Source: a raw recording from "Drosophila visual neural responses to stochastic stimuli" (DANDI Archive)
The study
The authors alter ion channel expression in single cell types of the motion-detection circuit in the optic lobe of living Drosophila, and ask how the timing of excitatory and inhibitory inputs to the direction-selective T4 and T5 cells relates to the speed tuning of motion detection.

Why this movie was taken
It is one of many recordings made to measure visual responses of individual cell types with and without such manipulations. Here a female fly expresses the bacterial sodium channel NaChBac in Tm3, a medulla neuron that excites T4. Tm3 carries GCaMP6f (brighter when calcium rises), imaged by two-photon at 930 nm. One grey fluorescence panel; no structures are labelled. Visual stimuli were used in the session, but what was shown during this clip is not stored. The clip is raw frames 363-1142 of 11577, 4 averaged per frame: 195 frames, about 0.31 s apart, 0 to 59.69 s at the stated 13 Hz (a series header says 3 Hz, taken to be an error). Frames appear already motion-corrected; black margins and jumps can remain, and 29 raw frames with large shifts were moved back. 1 px smoothing, fixed contrast, enlarged 2x; scale and orientation unknown. Horizontal stripes or uniform flicker are probably stray stimulus light. The clip was not chosen for its content and may be uneventful.

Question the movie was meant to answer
Does Tm3 calcium fluorescence change over time during the visual stimulus session in this fly and, if so, where and with what time course?

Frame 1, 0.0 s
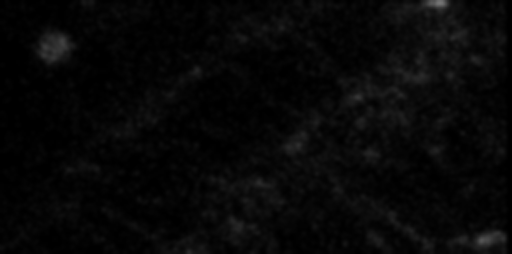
Tm3 neurons carry brightness-increase (ON) signals through the medulla. Each has a soma in the outer cell-body rind, arbors in several medulla layers, and an axon that continues to the lobula. From other work, light hyperpolarizes the lamina neuron L1, reducing its glutamatergic inhibition of Tm3; this acts partly through the chloride channel GluClα, and GABA receptors also shape the ON response (PMC6845231). Tm3 then depolarizes, calcium enters, and it releases acetylcholine onto T4 dendrites in medulla layer M10. T4 compares this relatively fast excitation with differently timed inputs to compute motion direction. NaChBac adds a slowly inactivating, voltage-gated sodium current, which could enlarge or prolong Tm3 depolarizations, or shift its resting activity. It does not always raise excitability: in Kenyon cells it lowered spiking and calcium influx (PMC12487611). The experiment asks how it changes the calcium response, and eventually T4's speed tuning.

Here Tm3 appears to be in a low-calcium state: GCaMP6f is faint across diffuse, broken bands that are probably layered arbors, with slightly stronger patches that may be clusters of terminals. A compact round profile set apart from these bands is probably a soma, and thin linear signals could be neurites. Brighter structures at the field edges cannot be identified. Dimness may also reflect sparse expression or the focal plane, and a single frame cannot separate resting calcium from indicator abundance, so this serves only as a baseline.

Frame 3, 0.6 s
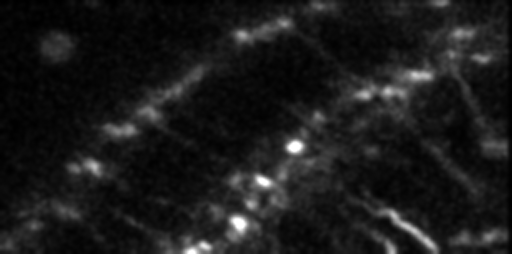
Tm3 neurons have gone from low to high calcium within about 0.6 s. The GCaMP6f rise is already clear at 0.3 s and continues to 0.6 s, in both rows of arbors and in the thin neurites connecting or leaving them. Every stretch of both rows brightens together, so a shared drive is likely, most simply a light increment relieving L1 inhibition across columns. In another fly of this dataset, with slowpoke RNAi instead of NaChBac in Tm3, the matching moment of the session holds the last of a regular series of shared rises 4 s apart. If both flies saw the same programme, this is a wide-field flash, and NaChBac is not needed to start the response, though it may steepen or enlarge it.

Compact, bouton-like swellings brighten most, probably because calcium channels are concentrated there and their small volume fills quickly. The probable soma stays about the same, which argues against a simple gain in illumination or stimulus light leaking in. A focal shift could contribute to the sharper neurites. The earlier dimness now looks mostly like low calcium rather than sparse expression, since the arbors lit up where faint bands already lay.

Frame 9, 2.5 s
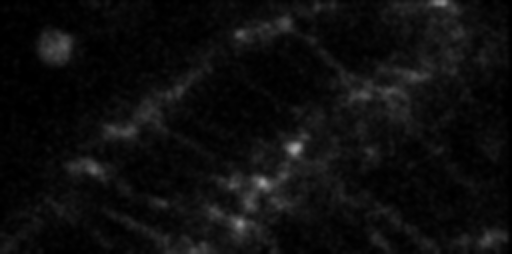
Tm3 neurons hold their calcium for about 2 s and then drop it together. GCaMP6f sags through both rows of arbors but still keeps about 60% of its peak rise at 2.2 s, then loses roughly half of what is left by 2.5 s. That late step probably marks the end of a sustained light step, after which L1 inhibition returns and pumps and exchangers clear calcium. In the slowpoke-RNAi fly, responses at the matching session time also end after about 2 s, but they sink to about a third of their peak before the end. A stronger plateau here is what NaChBac's slowly inactivating current could produce, yet these are single flies with different manipulations, and only an unmanipulated control could single out NaChBac.

The thick neurites beyond the inner arbors fade early, while the compact swellings remain bright until about 2.2 s and then dim more sharply. Clipping in the brightest swellings hides some of their earlier decline. The probable soma brightens by about 40% between 0.6 and 2.2 s as the arbors sag, so lost illumination is unlikely; this may be slower somatic calcium or a small focal shift. Focus could also explain some neurite fading, since one neurite linking the arbor rows stays visible.

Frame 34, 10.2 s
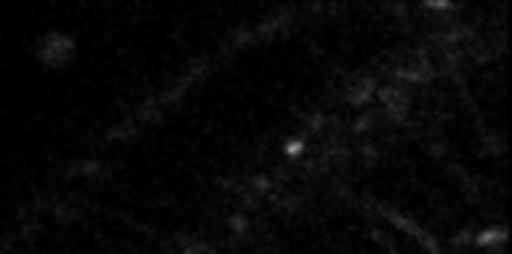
Tm3 neurons finish clearing calcium and then stay quiet: GCaMP6f is near its starting level in both rows of arbors by 3.7 s, and no second shared rise appears through 9.8 s. NaChBac therefore does not hold these cells permanently depolarized, although a steady shift in resting calcium cannot be judged without a control.

By 10.2 s one compact swelling in the inner row has doubled in brightness while its neighbours rise only slightly. The first event recruited many neurons at once, whereas here one Tm3 terminal leads, probably from a local visual input or a spontaneous, NaChBac-aided depolarization. T4 dendrites sampling it would receive excitation from few columns, if this is layer M10.

The probable soma fades steadily from 2.2 s, losing about two thirds of its signal by 9 s while the arbors stay flat and its outline keeps the same size. Calcium clearing slowly from a large cell body would look like this, but slow focal drift would too, so it is a weaker reference for illumination than earlier notes implied.

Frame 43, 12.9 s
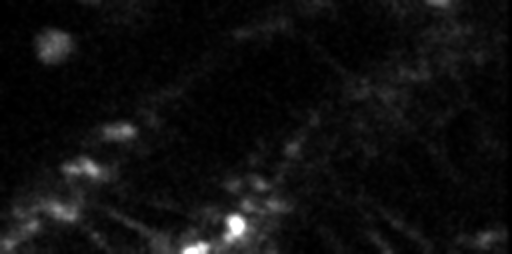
Tm3 neurons respond in two stages, first weakly and then strongly. By 10.5–11.1 s calcium has risen two- to threefold in much of both arbor rows, and at 11.7–12.0 s the weak activity reaches the end with diffuse arbors, where inner arbors roughly triple before dimming. It moves along the rows, so a weak stimulus crossing the visual field, or spreading excitability, could drive it. The comparison fly with slowpoke RNAi shows nothing at the matching session time, so it may belong to this fly's state, perhaps aided by NaChBac.

Between 12.3 and 12.9 s GCaMP6f then rises sharply in both arbor rows, but only toward the opposite end. Thin neurites crossing between the active stretches also brighten, so the two rows probably belong to the same cells, with arbors in two medulla layers of the same columns. Because medulla columns map visual space, a light increment in one part of the visual field is a likely cause.

The single swelling noted earlier leads the weak stage, peaks at 11.1 s, then fades through 12.9 s. The probable soma brightens more than threefold between 10.5 and 12.3 s, alongside the weak stage and just before the surge; slow somatic calcium or focal movement could do this.

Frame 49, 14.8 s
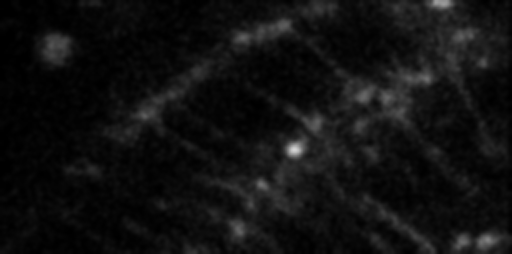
Tm3 activity now travels from column to column. Calcium rises first at the end already active at 12.9 s, reaches the middle of both arbor rows by 13.2–13.8 s and peaks further along at about 14.2 s. By 14.8 s the starting end is dim, while arbors and a neurite at the far end are just brightening. The earlier strong rise at one end was therefore the start of a sweep. Because columns map visual space, an ON edge or bar moving across the visual field is the likely cause. At the matching session time the slowpoke-RNAi fly also shows a sweep along its columns, which makes spread between NaChBac-excitable cells unlikely as the main explanation.

Both rows advance roughly in step, and crossing neurites light up with them, strengthening the case for shared columns. Neurites beyond the inner row, probably axons heading toward the lobula, also peak around 13.8–14.2 s. One inner swelling brightens within 0.3–0.6 s but is still elevated at 14.8 s, so calcium clears more slowly than it enters. The far end was not recorded at 13.2–13.5 s because those frames were displaced in plane, but its later peak at 14.2–14.8 s keeps the order clear.

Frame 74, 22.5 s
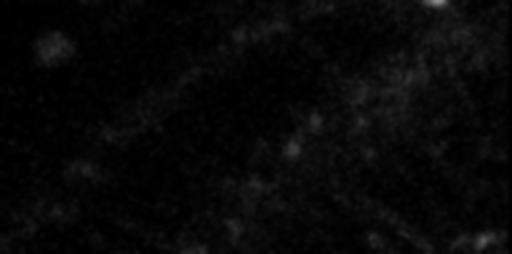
Tm3 neurons clear calcium quickly after the sweep and then stay quiet. By 16.0 s GCaMP6f is near baseline in both arbor rows, the crossing neurites and the far end that was just brightening at 14.8 s, so the last columns reached had only a brief response. The drive probably ended, as if an ON edge or bar had left the columns in view, letting L1 inhibition return while pumps extruded calcium.

Even the brightest inner swelling loses most of its signal within 1.2 s, faster than the fall after the first event. This weakens slow clearance as the reason for that earlier persistence and favours longer-lasting drive. NaChBac evidently does not force a long plateau after every response.

Through 22.5 s the swellings and outer arbors only flicker weakly, with no shared or travelling rise. The probable soma dims far more slowly, by about half over these 8 s, so lost illumination or focus is unlikely to explain the arbors' rapid collapse. Its slow fall at constant outline could be calcium leaving the cell body slowly.

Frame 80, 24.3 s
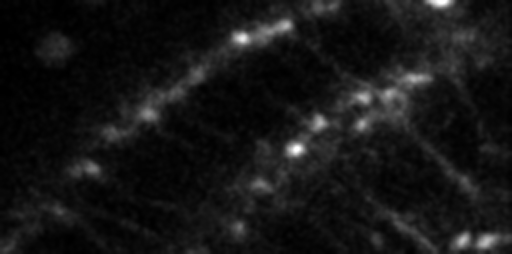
Tm3 neurons take up calcium again in two stages, led by the columns that the previous sweep reached last. GCaMP6f rises weakly by 23.1 s, most clearly toward the end with diffuse arbors in both rows, and changes little through 23.7 s. By 24.0 s it jumps in that half of both rows and in one mid-row swelling, and stays high at 24.3 s. The opposite end gains little, so this is not a field-wide response like the opening event. An ON edge or bar entering from the other side of the visual field would fit.

The weak first stage could be modest visual drive, with the jump reflecting stronger drive or depolarization reaching the range where NaChBac and calcium channels open. The slowpoke-RNAi fly responds at the matching time without an obvious weak stage, so the stage may depend on this fly's state, but single flies cannot settle it.

Crossing neurites and probable axons beyond the inner row brighten only a little so far. The probable soma hardly changes, arguing against stray light, though slight focal movement may sharpen some neurites.

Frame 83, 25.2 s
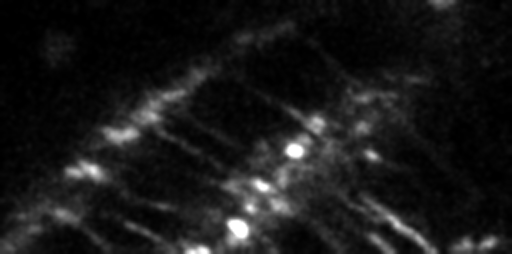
Tm3 activity sweeps across the columns, now in the opposite direction to the sweep at 12.9–14.8 s. Arbors at the end with diffuse arbors hold their calcium through 24.6 s, fade by 24.9 s and are dim by 25.2 s. Toward the opposite end, inner swellings that were faint at 24.3 s climb steeply by 24.9 s and are still bright or rising at 25.2 s. An ON edge or bar crossing the visual field the other way is the likely cause. The slowpoke-RNAi fly also sweeps at the matching session time, and its two sweeps run in opposite directions, which supports a moving stimulus over spread between NaChBac-excitable cells.

Both rows shift together, and the crossing neurites light up in matching order, again supporting shared columns. Probable axons beyond the inner row peak at 24.9 s and are already falling. One mid-row swelling stays clipped, so its own peak is hidden.

The probable soma and the fading end are under-recorded at 25.2 s, because part of that averaged frame is missing there. The fading end had already dropped at 24.9 s, so the order stands, but the soma's apparent dimming does not show a biological change.

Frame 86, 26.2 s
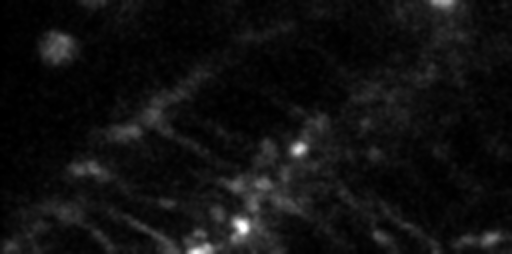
Tm3 neurons are clearing calcium after the latest sweep, and no new columns are visibly recruited. GCaMP6f falls along both arbor rows, the crossing neurites and the probable axons. Much of the drop in the inner swellings and axons comes by 25.5 s, with a slower decline to 26.2 s. This fits drive ending as an ON edge or bar leaves these columns, while pumps and exchangers extrude calcium.

The end activated first is now nearly dark, while two inner swellings and one at the late-recruited end stay bright. The order of recruitment explains part of this, since the late-recruited end peaks only at about 25.8 s. Those terminals may also have taken up more calcium, or simply hold more indicator. Their clipped peaks prevent a fair comparison of decay rates.

The probable soma is about twice as bright at 26.2 s as at 24.6 s, rising as the arbors fade, which rules out a general loss of illumination. A slower calcium rise in the cell body is possible. The frame at 25.5 s is displaced in plane, but the same swellings stay sharp in it, so focal change is not obvious, though it cannot be excluded for the soma.

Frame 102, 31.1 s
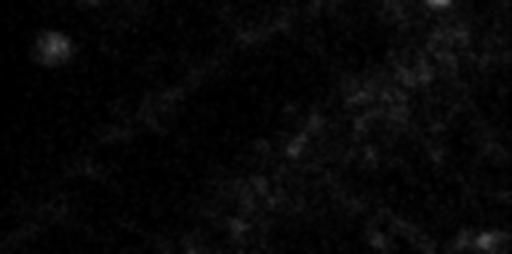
Tm3 neurons finish clearing calcium from the sweep and go quiet. GCaMP6f in the inner swellings falls steeply by 27.1 s, and both arbor rows, the crossing neurites and the probable axons are near baseline by 27.7 s. From then to 31.1 s only weak flicker remains, with no shared or travelling rise, as expected if L1 inhibition has returned and NaChBac has no depolarization to amplify.

The swellings that stayed bright at 26.2 s nearly vanish too, so extra indicator cannot explain most of that brightness; they held more calcium or kept their drive longer. One inner swelling stays slightly above its neighbours, perhaps from more indicator or higher resting calcium. The end activated first looks slightly brighter at 27.1 s, but sharper focus could explain this.

The probable soma still brightens to about 26.5 s, after the arbors have begun to fall, and then loses about half its signal by 31.1 s, so the arbors' collapse is not lost illumination. A slow rise and fall trailing the arbors suggests slow calcium in the cell body, with focus a weaker alternative. Shared responses have begun at about 0.3, 12 and 23 s, hinting at a repeating stimulus, though three onsets cannot establish that.

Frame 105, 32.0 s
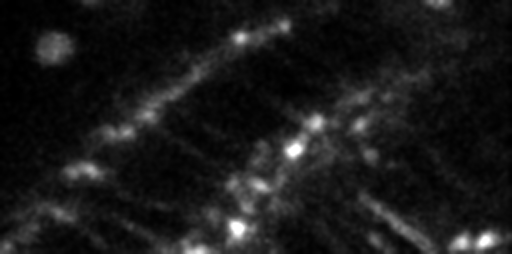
Tm3 neurons across many columns take up calcium together again, going from quiet to strongly active within about 0.3 s. At 31.4 s GCaMP6f has jumped in much of both arbor rows, most in the compact inner swellings. Most of these rise further by 31.7 s, then several soften slightly by 32.0 s. Such a fast shared onset fits an ON stimulus covering many columns and relieving L1 inhibition, with NaChBac possibly steepening the depolarization.

The end with diffuse arbors joins later: outer swellings there are faint at 31.4 s but bright at 32.0 s, and nearby inner arbors climb from 31.4 to 32.0 s, the furthest only weakly. This may be a fast sweep reaching further columns. Missing image area exaggerates the faintness of the outer end at 31.4 s and blanks it at 31.7 s. The thick probable axon stays near its 31.4 s level at 32.0 s, while a shorter one beside it is weaker.

The probable soma is about twice as bright at 32.0 s as at 31.1 s; its value at 31.4 s is lowered by the same missing area and cannot be used. Slow somatic calcium or a focal change could explain the gain. This response comes only about 8 s after the last onset, which weakens my suggestion of regular repetition.

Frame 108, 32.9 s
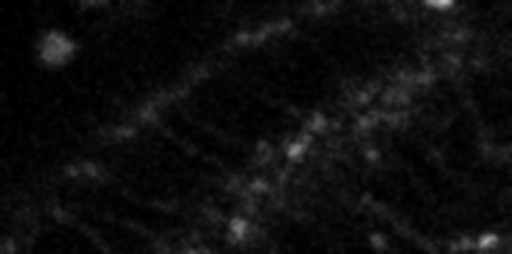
Tm3 neurons lose their drive and clear calcium across most columns. GCaMP6f falls in both arbor rows, the crossing neurites and the probable axons from 32.3 s, and most are weak by 32.9 s. The thick axon-like neurite drops most by 32.3 s, whereas the compact inner swellings fall more gradually and stay visible. They probably took up more calcium, although clipping hides the start of their decline.

This fall, mostly within about 0.9 s, is much quicker than after the opening event and close to GCaMP6f's usual decay. NaChBac is therefore not visibly sustaining this response.

At the end of the rows that was dimmest at 32.0 s, diffuse inner arbors and a short outer stretch hold or brighten slightly as their neighbours fade. A weak drive may be moving into those columns, but the gain is small and focal change could produce it. The probable soma dims by only about a fifth while most arbors lose more than half, so lost illumination does not explain the decline.

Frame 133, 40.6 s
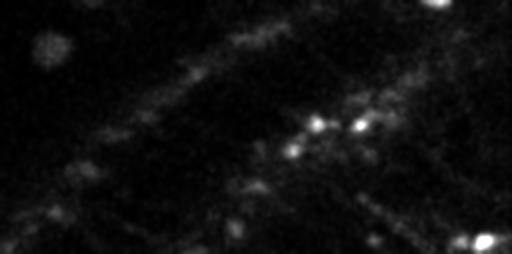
Tm3 neurons first pass activity to the last columns in view, then go quiet, then enter another response that builds gradually. At 33.2–33.8 s GCaMP6f peaks in the far end of both rows and in a neurite leaving it, where inner arbors more than double from their 32.9 s level, while the rest keeps fading. The response that began at 31.4 s therefore did move on along the columns, as an ON edge or bar leaving the field would cause. GCaMP6f then falls to its lowest level, and both rows stay quiet through 38.8 s.

From 39.1 s calcium rises in mid-row inner swellings, dips slightly at 39.7–40.0 s, and by 40.6 s is much higher, most strongly in three compact swellings; the outer row rises less. The probable axon brightens late, and a bright spot near it rises with the swellings from the start, so that spot, unidentified until now, probably belongs to Tm3. No clear travelling order appears, since the activity starts mid-row. The stepwise rise suggests strengthening visual drive, perhaps helped by NaChBac.

The probable soma dims slowly during the quiet period and is about half as bright again by 40.6 s, after the swellings began. Stray light is unlikely because crossing neurites and axons stay faint at first.

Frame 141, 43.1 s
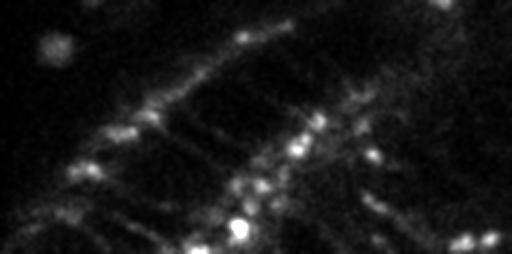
Tm3 neurons finish one response, partly clear their calcium, and then start another that favours different columns. The gradual build-up peaks around 40.9 s, when the inner swellings and the thick probable axon are brightest. GCaMP6f then falls in both rows through 42.2 s, and the axon drops sooner than the most persistent inner swelling.

By 42.8 s calcium surges in a compact swelling toward one end of the inner row, and much of the outer row brightens too. By 43.1 s a cluster of mid-row inner swellings joins, and crossing neurites and the axon strengthen. One swelling prominent at 40.9 s stays dim, as do the diffuse arbors at the opposite end. An ON edge or bar reaching new columns could recruit them in this order, but two frames cannot establish a sweep.

The probable soma stays nearly steady, so stray light is unlikely. However, crossing neurites had already sharpened while the arbors were fading, so a focal shift may exaggerate the change in active swellings. The partial recovery between responses again argues against NaChBac locking Tm3 into a long plateau.

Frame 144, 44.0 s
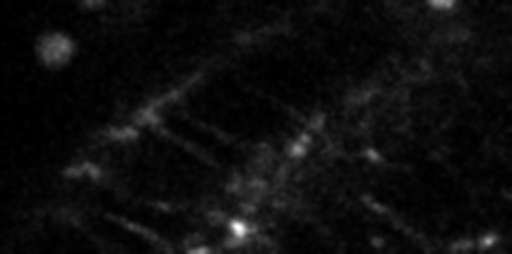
Tm3 neurons lose their drive almost as soon as they have responded, and they clear calcium together. GCaMP6f falls in both arbor rows from 43.4 s, and most mid-row inner swellings are faint by 44.0 s. No further columns light up, and the diffuse arbors at the opposite end stay dim, so this stretch does not support the sweep I suggested at 43.1 s. A brief ON stimulus over part of the visual field fits better, with L1 inhibition probably returning while pumps extrude calcium.

The mid-row swellings fade over roughly 0.6–0.9 s, close to GCaMP6f's usual decay, so NaChBac adds no obvious plateau here. The brightest inner swelling stays high, but clipping hides its early decline, and it may simply have loaded more calcium or hold more indicator.

Crossing neurites fade less than the swellings, perhaps because they had gained less calcium or because focus favours them. The probable soma stays at about the same level, so lost illumination does not explain the collapse.

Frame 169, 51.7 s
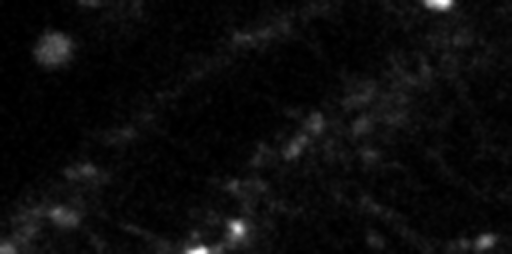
Tm3 neurons clear the last response and go quiet, then a weak response starts mid-row and drifts along the columns before a stronger one begins at the other end. GCaMP6f is near baseline in most of both arbor rows by 45.2 s and stays low through 48.9 s. The brightest inner swelling collapses too, so its persistence at 44.0 s reflected calcium more than extra indicator.

Mid-row inner swellings rise weakly by 49.2 s and strongly by 50.2 s, and by 50.8–51.1 s the weak activity reaches the end with diffuse arbors and the outer row above it. From 51.4 s it fades while swellings at the opposite end, in both rows, light up. Activity does not pass through the columns between, so these are probably two responses, not one handover: a weak one moving toward the diffuse end, and a new one starting where the sweep at 12.9 s also began. NaChBac evidently does not keep the first columns active as others join.

Crossing neurites and probable axons gain little, so this drive may be weaker. The probable soma roughly doubles between 49 and 51.7 s, from slow somatic calcium or focus, but a uniform gain in light would not make some columns fade while others rise.

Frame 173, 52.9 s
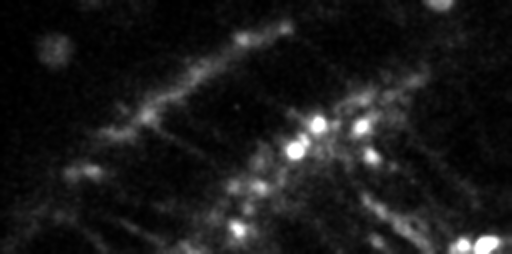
Tm3 neurons are recruited column after column in a clear sweep, running from the end active at 51.7 s toward the end with diffuse arbors. GCaMP6f strengthens at the starting end by 52.0 s, spreads to neighbouring swellings in both rows by 52.3 s, and jumps in the mid-row inner swellings by 52.6 s. By 52.9 s the diffuse arbors have joined while the starting end fades, so calcium is already clearing behind the front. An ON edge or bar crossing the visual field is the likely cause.

This runs in the same direction as the sweep at 12.9–14.8 s and opposite to the one at 24–25 s, as if the same path were shown again. Like the first sweep, it follows a weaker response that had just faded.

Crossing neurites and probable axons brighten too, suggesting stronger drive than at 50.5 s. Displaced frames leave the probable soma and the outer row's far end largely unrecorded at 52.3–52.6 s, but the mid-row order holds. NaChBac may steepen these rises; only a control could tell.

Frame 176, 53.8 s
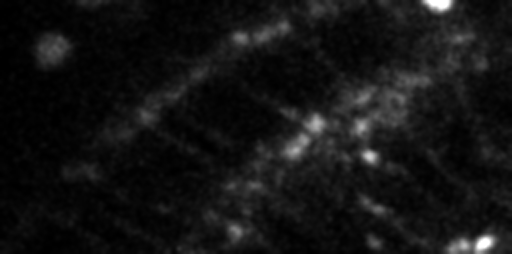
Tm3 activity completes its sweep: the front moves into the last columns in view while calcium clears behind it. At 53.2 s GCaMP6f peaks in the far stretch of the outer row, and the diffuse inner arbors strengthen, along with a crossing neurite and a thin process beyond the inner row. By 53.5 s faint arbors further along both rows appear, and another thin process lights up at that end. These weak late signals persist at 53.8 s as the other arbors dim. This ordered recruitment supports an ON edge or bar leaving these columns, rather than a reversal.

The mid-row inner swellings lose much of their signal by 53.8 s, within about 0.9 s of their bright state, though clipping hides when the fall began. The thick probable axon fades sooner. That timing is close to GCaMP6f's usual decay, so NaChBac adds no obvious plateau. The probable soma is steady or slightly brighter, so lost illumination is unlikely. A structure cut by the field edge brightens with the far columns, as it also did at 24.3 and 33.8 s, so it is probably part of a responding Tm3 neuron rather than a sign of focal movement.

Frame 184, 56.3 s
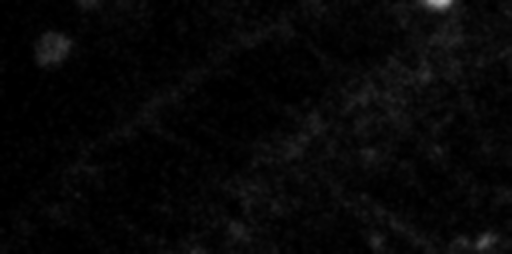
Tm3 neurons clear the calcium left by the sweep and return to quiet in all the columns in view. GCaMP6f falls steeply in both arbor rows by 54.8 s, then declines more slowly, leaving only faint bands by 56.3 s. The fast part fits drive ending, with L1 inhibition probably returning. The slow tail may be pumps and exchangers removing residual calcium, or weak drive fading.

The mid-row inner swellings and one compact swelling just beyond them remain visible until about 55.4 s, then nearly vanish, so they probably had more calcium to clear. The last-recruited arbors fade with the rest and no further columns join, consistent with the stimulus having left. NaChBac produces no sustained plateau, though it could contribute to the tail; only a control could tell.

A cluster at the field edge beyond the inner row dims alongside the arbors, so it may be Tm3 terminals. The probable soma dims by about 40%, but more slowly than the arbors, so focus or illumination cannot explain most of the collapse.

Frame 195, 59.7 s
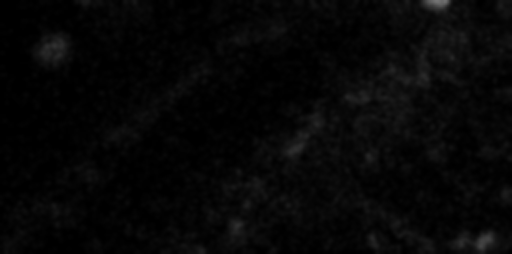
Tm3 neurons stay quiet to the end of the clip, with calcium near its resting level in both arbor rows. GCaMP6f only flickers weakly in the frames sampled, and no shared or travelling rise appears, so the columns in view probably receive little ON drive while L1 inhibition holds. The faint bands left at 56.3 s do not fade further, which suggests that the slow tail had already ended and that what remains is mostly resting indicator signal.

The mid-row inner swellings look slightly brighter at 59.1 and 59.7 s, but this is barely beyond the flicker and does not establish a new response. The probable soma dims a little, so focus may have drifted slightly.

Across the minute, Tm3 calcium rose in discrete episodes, some shared and some sweeping across columns, and each returned to quiet or nearly so. NaChBac therefore leaves these neurons able to reset; whether it enlarges or prolongs their responses, or shifts resting calcium, needs control flies and the stimulus record.

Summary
Tm3 neurons carry ON signals through the medulla to T4. From other work, light relieves L1's glutamatergic inhibition of Tm3, with GABA receptors also contributing (PMC6845231); Tm3 depolarizes, calcium enters, and it releases acetylcholine onto T4. NaChBac adds a slowly inactivating sodium current that could enlarge or prolong this, though in Kenyon cells it lowered excitability (PMC12487611).

Here Tm3 calcium rose in discrete episodes, separated by full or partial recovery. All arbors rose together at 0.3–0.6 s, kept about 60% of the rise to 2.2 s, then dropped. Activity swept across columns at 12.3–14.8 s, in the opposite direction at 24.0–25.8 s, and in the first direction again at 51.4–53.8 s. A fast response at 31.4 s reached the far columns by 33.5 s. A build-up at 39.1–42.2 s and a rise at 42.5–44.0 s favoured different columns. Weaker activity at 10.2–12.0, 23.1–23.7 and 49.2–51.4 s preceded the three sweeps. The cells were quiet from 56.3 s to the end. Sweeps probably reflect ON edges or bars crossing the visual field, since columns map visual space.

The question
Yes, Tm3 calcium fluorescence changes over time, and the movie shows this clearly. It rises in both arbor rows, most strongly in compact inner swellings, and also in crossing neurites and probable axons. Rises often take 0.3–0.6 s, and swellings usually lose half their signal in 0.6–1.2 s, longer where clipped. Compare the quiet frames at 0.0, 31.1 and 59.7 s with 14.8 s (far columns active late in a sweep) and 44.0 s (a response fading, one inner swelling still bright).

The wider question is only partly answered. The stimulus record is missing, but a slowpoke-RNAi fly, aligned by session time, shows the last of a regular series of shared rises at the opening event, then two sweeps in opposite directions at the times of the first two here. If both flies saw the same programme, these are a wide-field flash and two moving edges. In that fly the flash response sank to about a third of its peak before ending, so the fuller plateau here could be NaChBac's work. Two single flies, both manipulated, cannot show that. Clipping, displaced frames and possible focal drift limit exact kinetics.

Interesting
1. The probable soma follows a slower course: it brightens around each episode, often about 1–2 s after the arbors but sometimes before a sweep, and fades over several seconds at constant outline. Slow somatic calcium, in this cell or one whose arbors are out of view, would fit; activity-linked focal movement is the alternative. Confidence is moderate for the time course, low for the cause. Sparse labelling with volumetric imaging would link soma to arbor.

2. Probable axons often lose signal before the inner swellings (32.3, 42.2, 53.8 s). Swellings may load more calcium or clear it more slowly, giving T4 longer-lasting input than axonal calcium suggests. Confidence is moderate to low, because clipping hides peak timing. Unclipped, faster imaging of single cells, with a voltage indicator, would test it.

3. Weak activity precedes the three sweeps and, at 10.2–12.0 and 49.2–51.4 s, starts in mid-row swellings and drifts toward the far end. The slowpoke-RNAi fly shows no clear counterpart before its two sweeps. It could be a faint stimulus seen only from this fly's position, or NaChBac-aided excitability. Confidence is moderate for the pattern, low for the cause. Recording in darkness, with and without NaChBac, would distinguish these.

